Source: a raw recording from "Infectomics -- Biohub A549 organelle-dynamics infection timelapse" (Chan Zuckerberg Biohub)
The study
Live human lung adenocarcinoma A549 cells carrying fluorescent reporters are filmed over time by light-sheet and label-free microscopy, with or without virus, to follow organelles during infection. With this marker there are 45 Zika fields (MOI 5, five wells) and 9 uninfected fields (one well).

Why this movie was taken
It is one field of this systematic collection, not chosen for what it shows, and may be uneventful. Cells received Zika virus at MOI 5. Left: fluorescence, green = SEC61B (endoplasmic reticulum), magenta = pAL17 (viral infection reporter). From general knowledge, not the record, such flavivirus sensors are ER-anchored and move into the nucleus once cut by the viral protease. Right: label-free phase of the same field, one plane. 57 frames, 30 min apart, 5 to 33 h after infection; 0.260 µm per pixel. The archive lists an empty frame, shown black (the '9' is probably the frame number). Fluorescence is a projection that may not span the whole cell depth, with gamma 0.7 and fixed contrast; bright parts can saturate. Bleaching, drift and focus are uncorrected. Fields of one well may overlap.

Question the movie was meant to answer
Do the ER, the reporter's location and the cells' shape and number change over this period, and if so when and in which cells?

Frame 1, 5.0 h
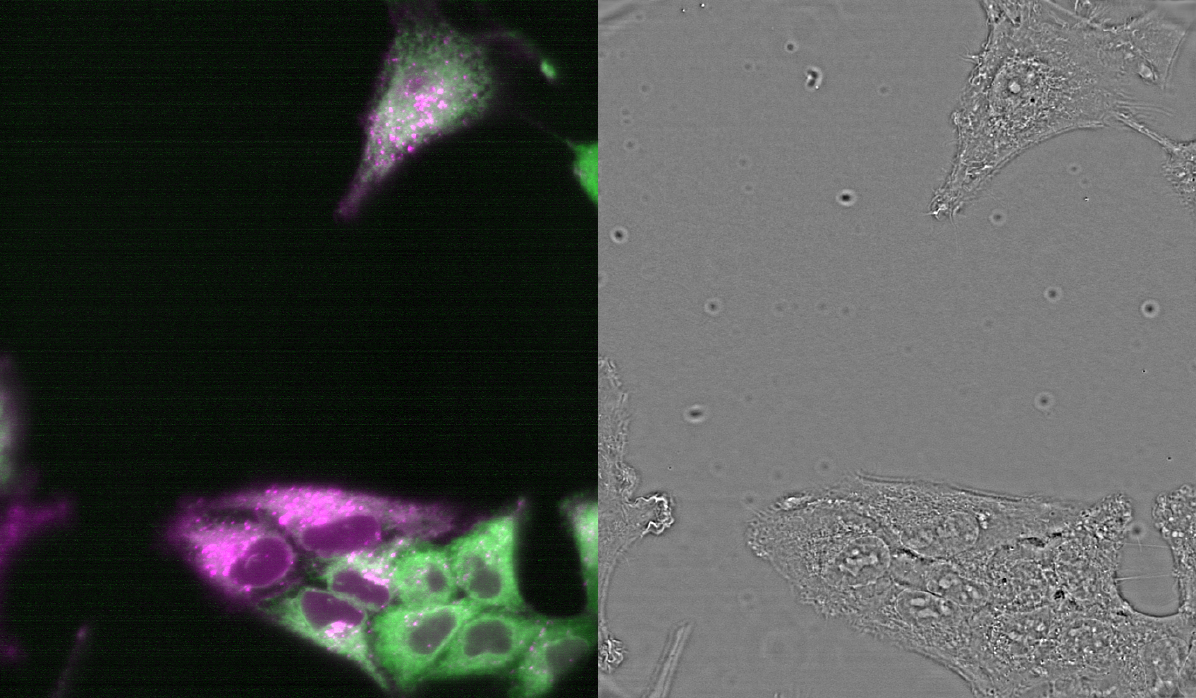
These A549 lung epithelial cells carry SEC61B, a translocon subunit that marks the ER and the nuclear envelope continuous with it, and the pAL17 infection reporter. In other work, Zika virus delivers an RNA genome that ER-bound ribosomes translate into a polyprotein. The viral NS2B-NS3 protease and host enzymes cut it, and viral proteins then remodel ER membranes into replication compartments. If pAL17 is a typical ER-anchored sensor, protease activity should free its fluorescent part to enter the nucleus, so the movie asks whether that shift and ER rearrangement occur, and in which cells.

At 5 h the cells are flat and well attached: an adherent island, a spread cell lying apart from it, and others partly in view, with nuclei and nucleoli clear in phase. SEC61B fills the cytoplasm and outlines nuclei in the island's interior cells, but is scarcely detectable in two reporter-rich cells at its edge, so expression differs greatly between cells. The reporter concentrates in puncta and clusters beside nuclei, possibly Golgi or endolysosomes, rather than tracing the ER. Four island nuclei also contain a dimmer, diffuse reporter signal. This could be early cleavage, but basal leakage in high expressors is at least as likely; only a rising nuclear share would favour protease activity.

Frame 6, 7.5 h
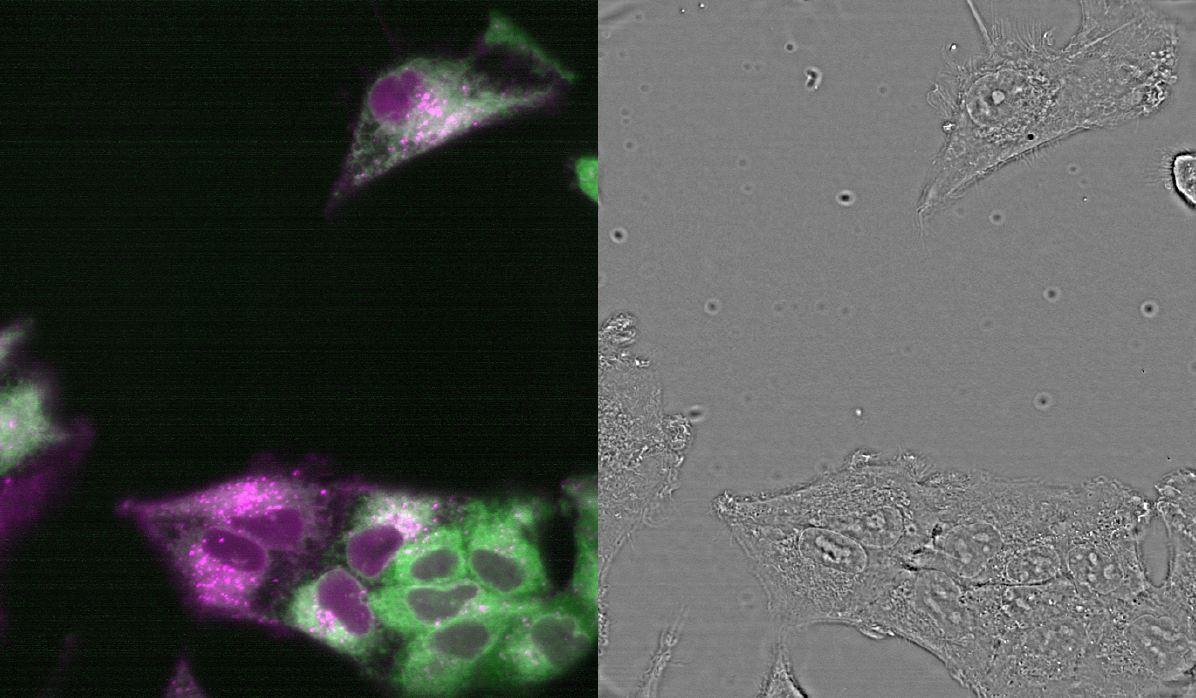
The cells are mainly crawling and reshaping, with no clear sign yet that infection has changed the ER. Ruffles form and collapse along the island's free edge, probably from actin-driven protrusion. Its two reporter-rich cells spread, and by 7.5 h their compact perinuclear reporter masses have loosened into scattered puncta. That fits vesicles spreading out as the cells flatten and their nuclei move, although altered endolysosomal trafficking is possible. The fluorescence-poor zone beside them still contains cell material in phase, so it is probably thin cytoplasm rather than a break in the island.

The same four island nuclei hold diffuse reporter without a clear rise, while the SEC61B-rich neighbours' nuclei stay low. The isolated cell's nucleus shows reporter by 5.5 h, fades into the overlying signal around 7 h and stands out again at 7.5 h. Because it fluctuates as the cell changes shape, overlap or focus may explain it as well as cleavage does. SEC61B still outlines intact nuclei, and no fully visible cell divides or dies.

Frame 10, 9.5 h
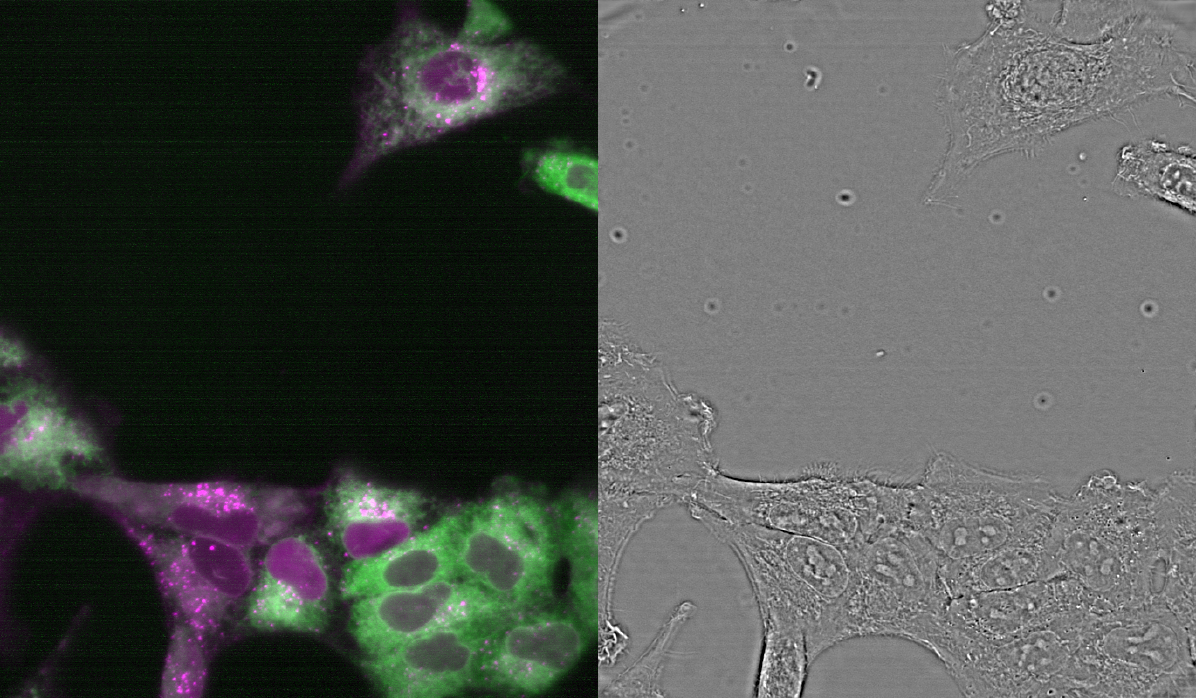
Two of the island's SEC61B-positive cells are now loading their nuclei with reporter, probably the first sign of protease activity. From 7.5 to 9.5 h the nuclear signal about doubles in the upper of the two and rises about 40% in the lower, while the two reporter-rich cells' nuclei dim slightly and SEC61B-rich neighbours stay flat, so neither exposure nor leakage explains it. A similar sensor began entering nuclei about 8 h after dengue infection (PMC9640912). The isolated cell's nucleus shows no such rise. A reporter-positive nucleus also enters view in the left-hand cell. The ER and nuclear envelopes remain intact.

The island is also joining its neighbours. The tip of its upper reporter-rich cell stays short of the left-hand cell through 8.5 h, but by 9.5 h the two touch through a drawn-out bridge. A pointed cell approaching from below also reaches the lower reporter-rich cell. The ruffled free edges between contacts become smooth and arched, probably because actomyosin pulls between the new anchor points. Whether cadherin junctions have formed cannot be seen.

The upper reporter-rich cell's puncta regather beside its nucleus by 8.5 h, and the isolated cell's puncta cluster against its nucleus by 9.5 h. This reversibility favours ordinary vesicle positioning over lasting trafficking damage.

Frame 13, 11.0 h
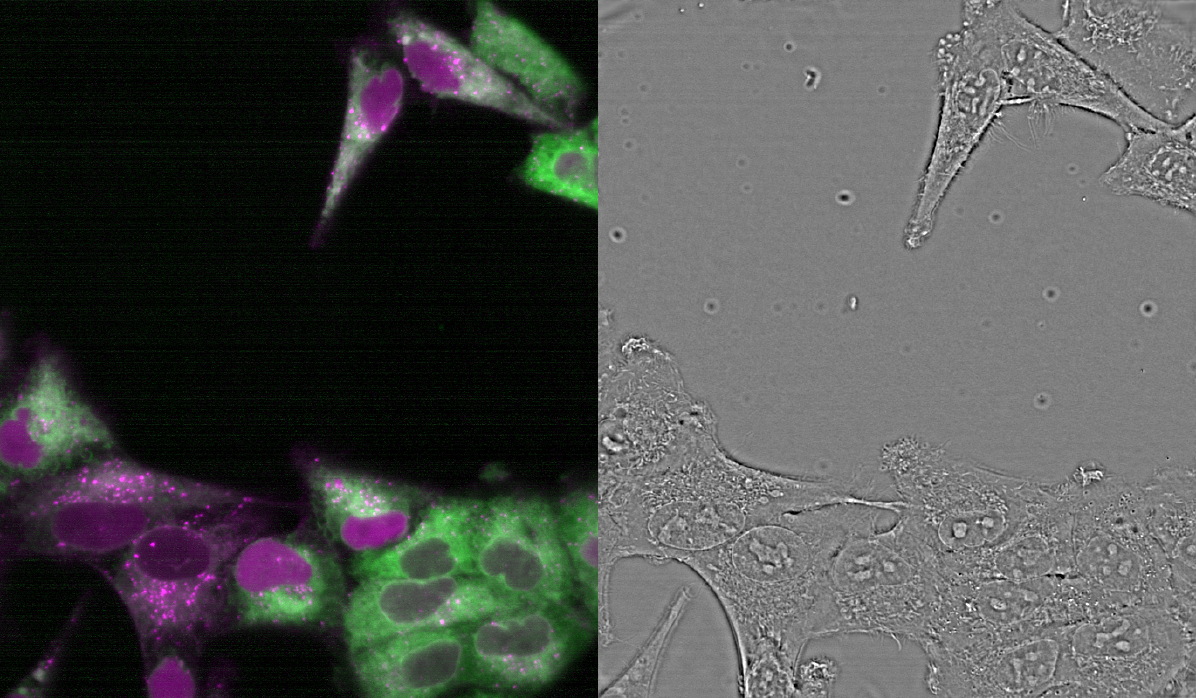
The isolated cell appears to divide. It is spread with one nucleus at 9.5 h; by 10 h it has drawn in onto retraction fibres, with two reporter-poor areas ringed by ER, probably separating chromosome sets late in mitosis. By 10.5 h two daughters are present, each with a reporter-positive nucleus, and they elongate and spread, one reaching a SEC61B-rich neighbour. Infection, if present, has not prevented division here. The reporter's loss from the chromosome areas and rapid return suggest that its nuclear pool is soluble and imported as envelopes reform. The daughters' nuclei are only about a quarter brighter than their mother's, and compactness could explain that, so they do not establish cleavage.

In the island, the upper reporter-rich cell moves toward the left-hand cell, leaving a thinning tether and small gap behind; its puncta disperse again by 11 h. The nucleus of the SEC61B-positive cell at the island's free edge keeps brightening, to nearly three times its 7.5 h level, as reporter around it fades, which favours cleavage. The SEC61B-positive cell below, next to the reporter-rich pair, holds the gain it made by about 10 h and is also a candidate for cleavage. Both reporter-rich cells' nuclei dim and SEC61B-rich cells' nuclei stay low. The ER of both groups shows no clear reorganization.

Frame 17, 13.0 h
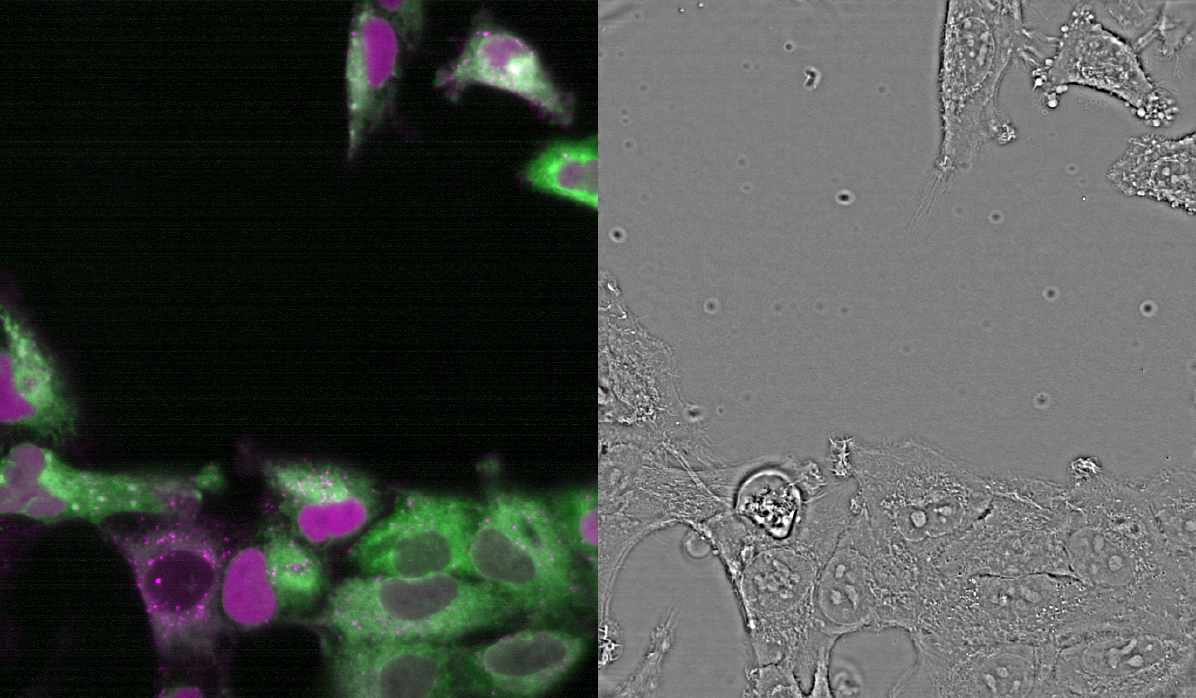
The island's upper reporter-rich cell dies. It is spread, with an intact nucleus, at 11 h; by 11.5 h it has collapsed onto its neighbour as a cluster of blebs, and by 12.5–13 h it is a compact granular remnant. The sequence suggests apoptosis, perhaps ending in membrane rupture. Most of its reporter signal vanishes, through leakage or because the remnant rises out of the fluorescence range. Its nuclear reporter was dim just before death, so this gives no evidence of protease-driven killing; transgene stress is also possible.

An elongated SEC61B-positive cell with a lobed, reporter-positive nucleus advances into the vacated space. It arrives carrying bright SEC61B foci, and the left-hand cell gains them by 12 h, the first clear ER change: probably viral membrane remodelling, since Zika gathers ER into clusters at several sites (PMC10754076), though overexpression aggregates are possible.

Reporter entry also spreads. The isolated cell's daughters, steady until 11.5 h, gain about a third more nuclear reporter from 12 h, and the island's edge cell gains another quarter, while the candidate levels off and SEC61B-rich nuclei stay low. At the upper right, a SEC61B-positive cell loses its nuclear reporter at 12 h, rounds by 12.5 h and is spreading again, blebbing, at 13 h, probably after mitosis, though a sister is not clearly resolved.

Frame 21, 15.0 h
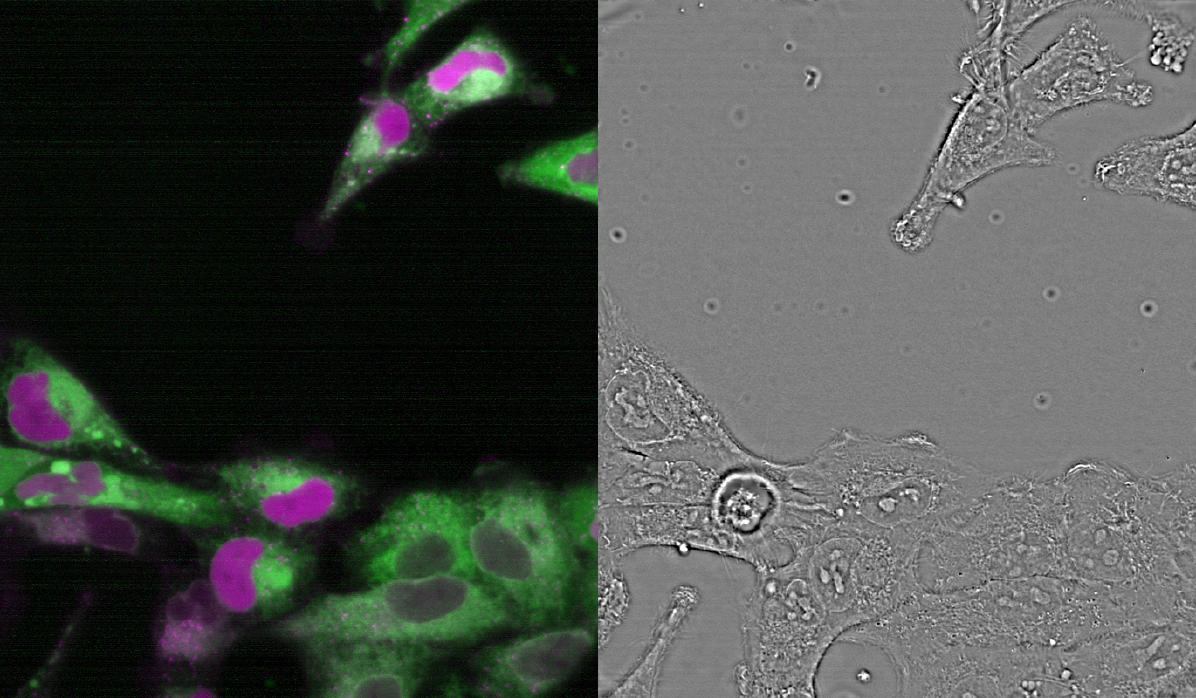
The cells with reporter-filled nuclei now show a second feature suggestive of infection: their ER packs against one side of the nucleus. In the island cell beside the reporter-rich one, a SEC61B mass already present at 13 h becomes more compact as its nucleus bends into a kidney shape and its reporter puncta fade. The left-hand and upper-right cells also have indented nuclei facing ER-dense areas by 15 h. In other work, Zika replication compartments gather beside the nucleus, so this pairing favours infection with reporter cleavage, though a crowded centrosome–Golgi region could look similar. The SEC61B-rich neighbours keep oval, reporter-low nuclei and spread ER.

The surviving reporter-rich cell contracts by 14 h and forms two daughters by 14.5 h, whose nuclei stay reporter-low. High reporter expression alone therefore does not fill nuclei, which weakens the leakage explanation. The upper-right cell's nucleus brightens as it respreads, but postmitotic import may contribute.

SEC61B foci enlarge in the elongated left-hand cell, possibly by merging; overexpression remains possible.

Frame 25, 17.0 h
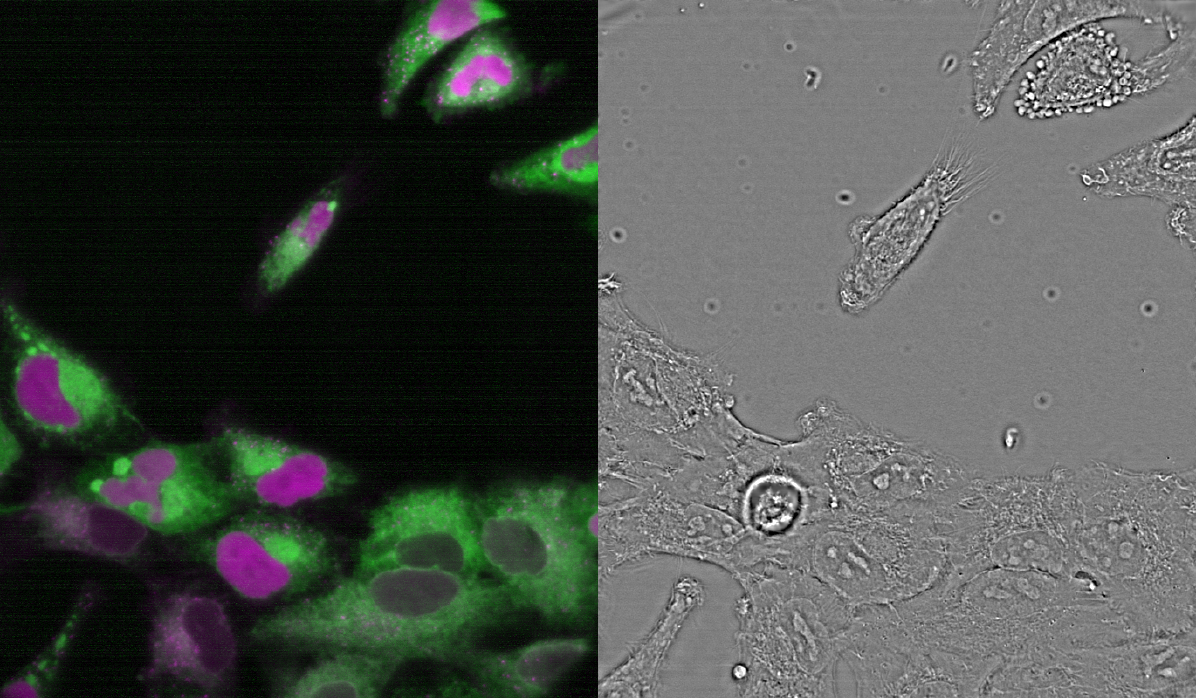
The cells with reporter-filled nuclei are diverging from their SEC61B-rich neighbours, now in shape as well as ER. The small upper cell pulls free of its partner by 16.5 h and moves away, trailing retraction fibres and blebbing at its front, so contractility is probably outpacing adhesion. Its nucleus is smooth and bright at 16 h but folded and dimmer by 17 h; distortion, focus or nuclear leakage could explain this. Its former partner contracts and becomes ringed with blebs. Both could be stressed or dying, but neither has collapsed, and blebbing alone does not establish death.

The elongated left-hand cell shortens while its SEC61B foci become rounder and its lobed nucleus bends around them, consistent with ER masses deforming it. The island candidate's nucleus becomes more oval although its compact ER persists, so nuclear indentation is a less reliable sign than ER clustering.

The SEC61B-rich cells keep oval, reporter-low nuclei and spread ER. The mitotic daughters' nuclei also stay reporter-low, further weakening simple leakage as the explanation.

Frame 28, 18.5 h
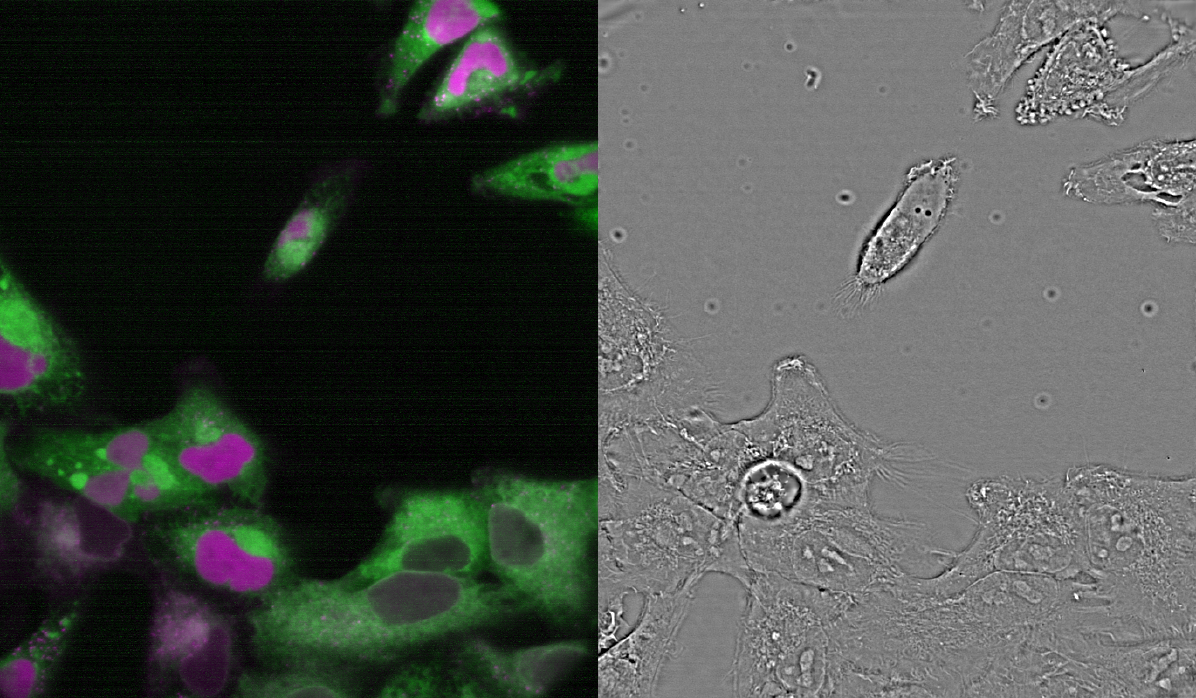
The reporter-filled cells stay contractile, but the blebbing has so far not been lethal. The small detached cell shrinks into a bleb-covered oval at 17.5–18 h, then re-elongates with a smooth outline by 18.5 h. Its retraction fibres now lie at the opposite end, so it has probably reversed direction. Its former partner also loses, regains and partly loses its blebs, which favours fluctuating cortical tension over death.

At the island's edge, the upper reporter-filled cell draws away from the SEC61B-rich sheet. Retraction fibres and a widening notch mark the lost contact, while it extends a new protrusion.

In the foci-bearing cell, the nuclear lobes look almost separate around an ER mass by 18 h; thin bridges may remain. The island candidate's nucleus dents again against its compact ER. In the right-hand cell, SEC61B-poor holes appear from 18 h, possibly vacuoles, which Zika induces in other work, although gaps between folds could look similar.

The SEC61B-rich cells keep reporter-low, oval nuclei and spread ER.

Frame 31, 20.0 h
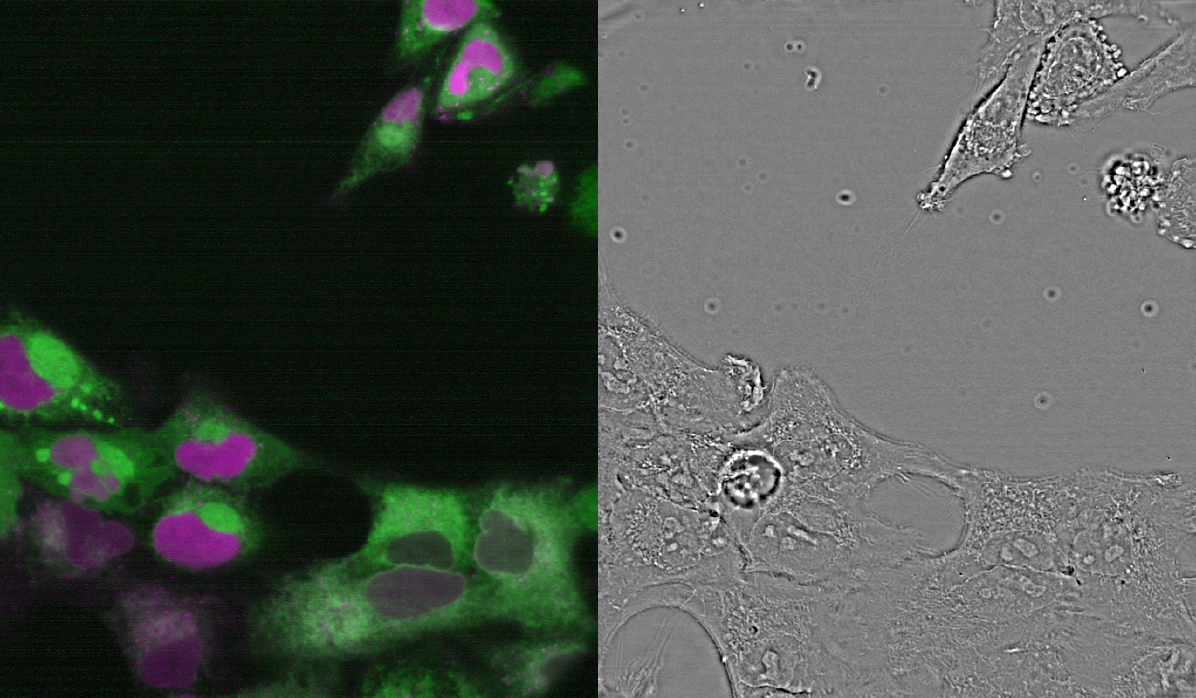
The two daughters of the reporter-rich cell may now be beginning reporter cleavage. Their nuclei, low after mitosis, brighten gradually in both cells from 18.5 to 20 h, about twofold in the upper and a quarter in the lower, and become about as bright as much of the surrounding cytoplasm. The rise is modest in absolute terms, so leakage or focus remains possible, but SEC61B-rich neighbours' nuclei show no comparable gain.

In the left-hand cell and the island candidate, ER is packed into dense, smooth ovals against bent nuclei. SEC61B foci also enlarge in the left-hand cell's advancing front, consistent with viral membrane remodelling or overexpression aggregates.

The cell with SEC61B-poor holes is still spread at 19 h, though the holes have closed, then retracts largely out of view by 19.5 h, leaving retraction fibres. A bleb cluster with clumped SEC61B and a small reporter-positive body at 20 h is probably that cell dying by apoptosis, though the gap prevents certainty.

The small detached cell stretches, contacts its former partner's group, then retracts its tail. The island's upper reporter-filled cell reconnects with the SEC61B-rich sheet, enclosing a gap, so these cells still migrate and adhere.

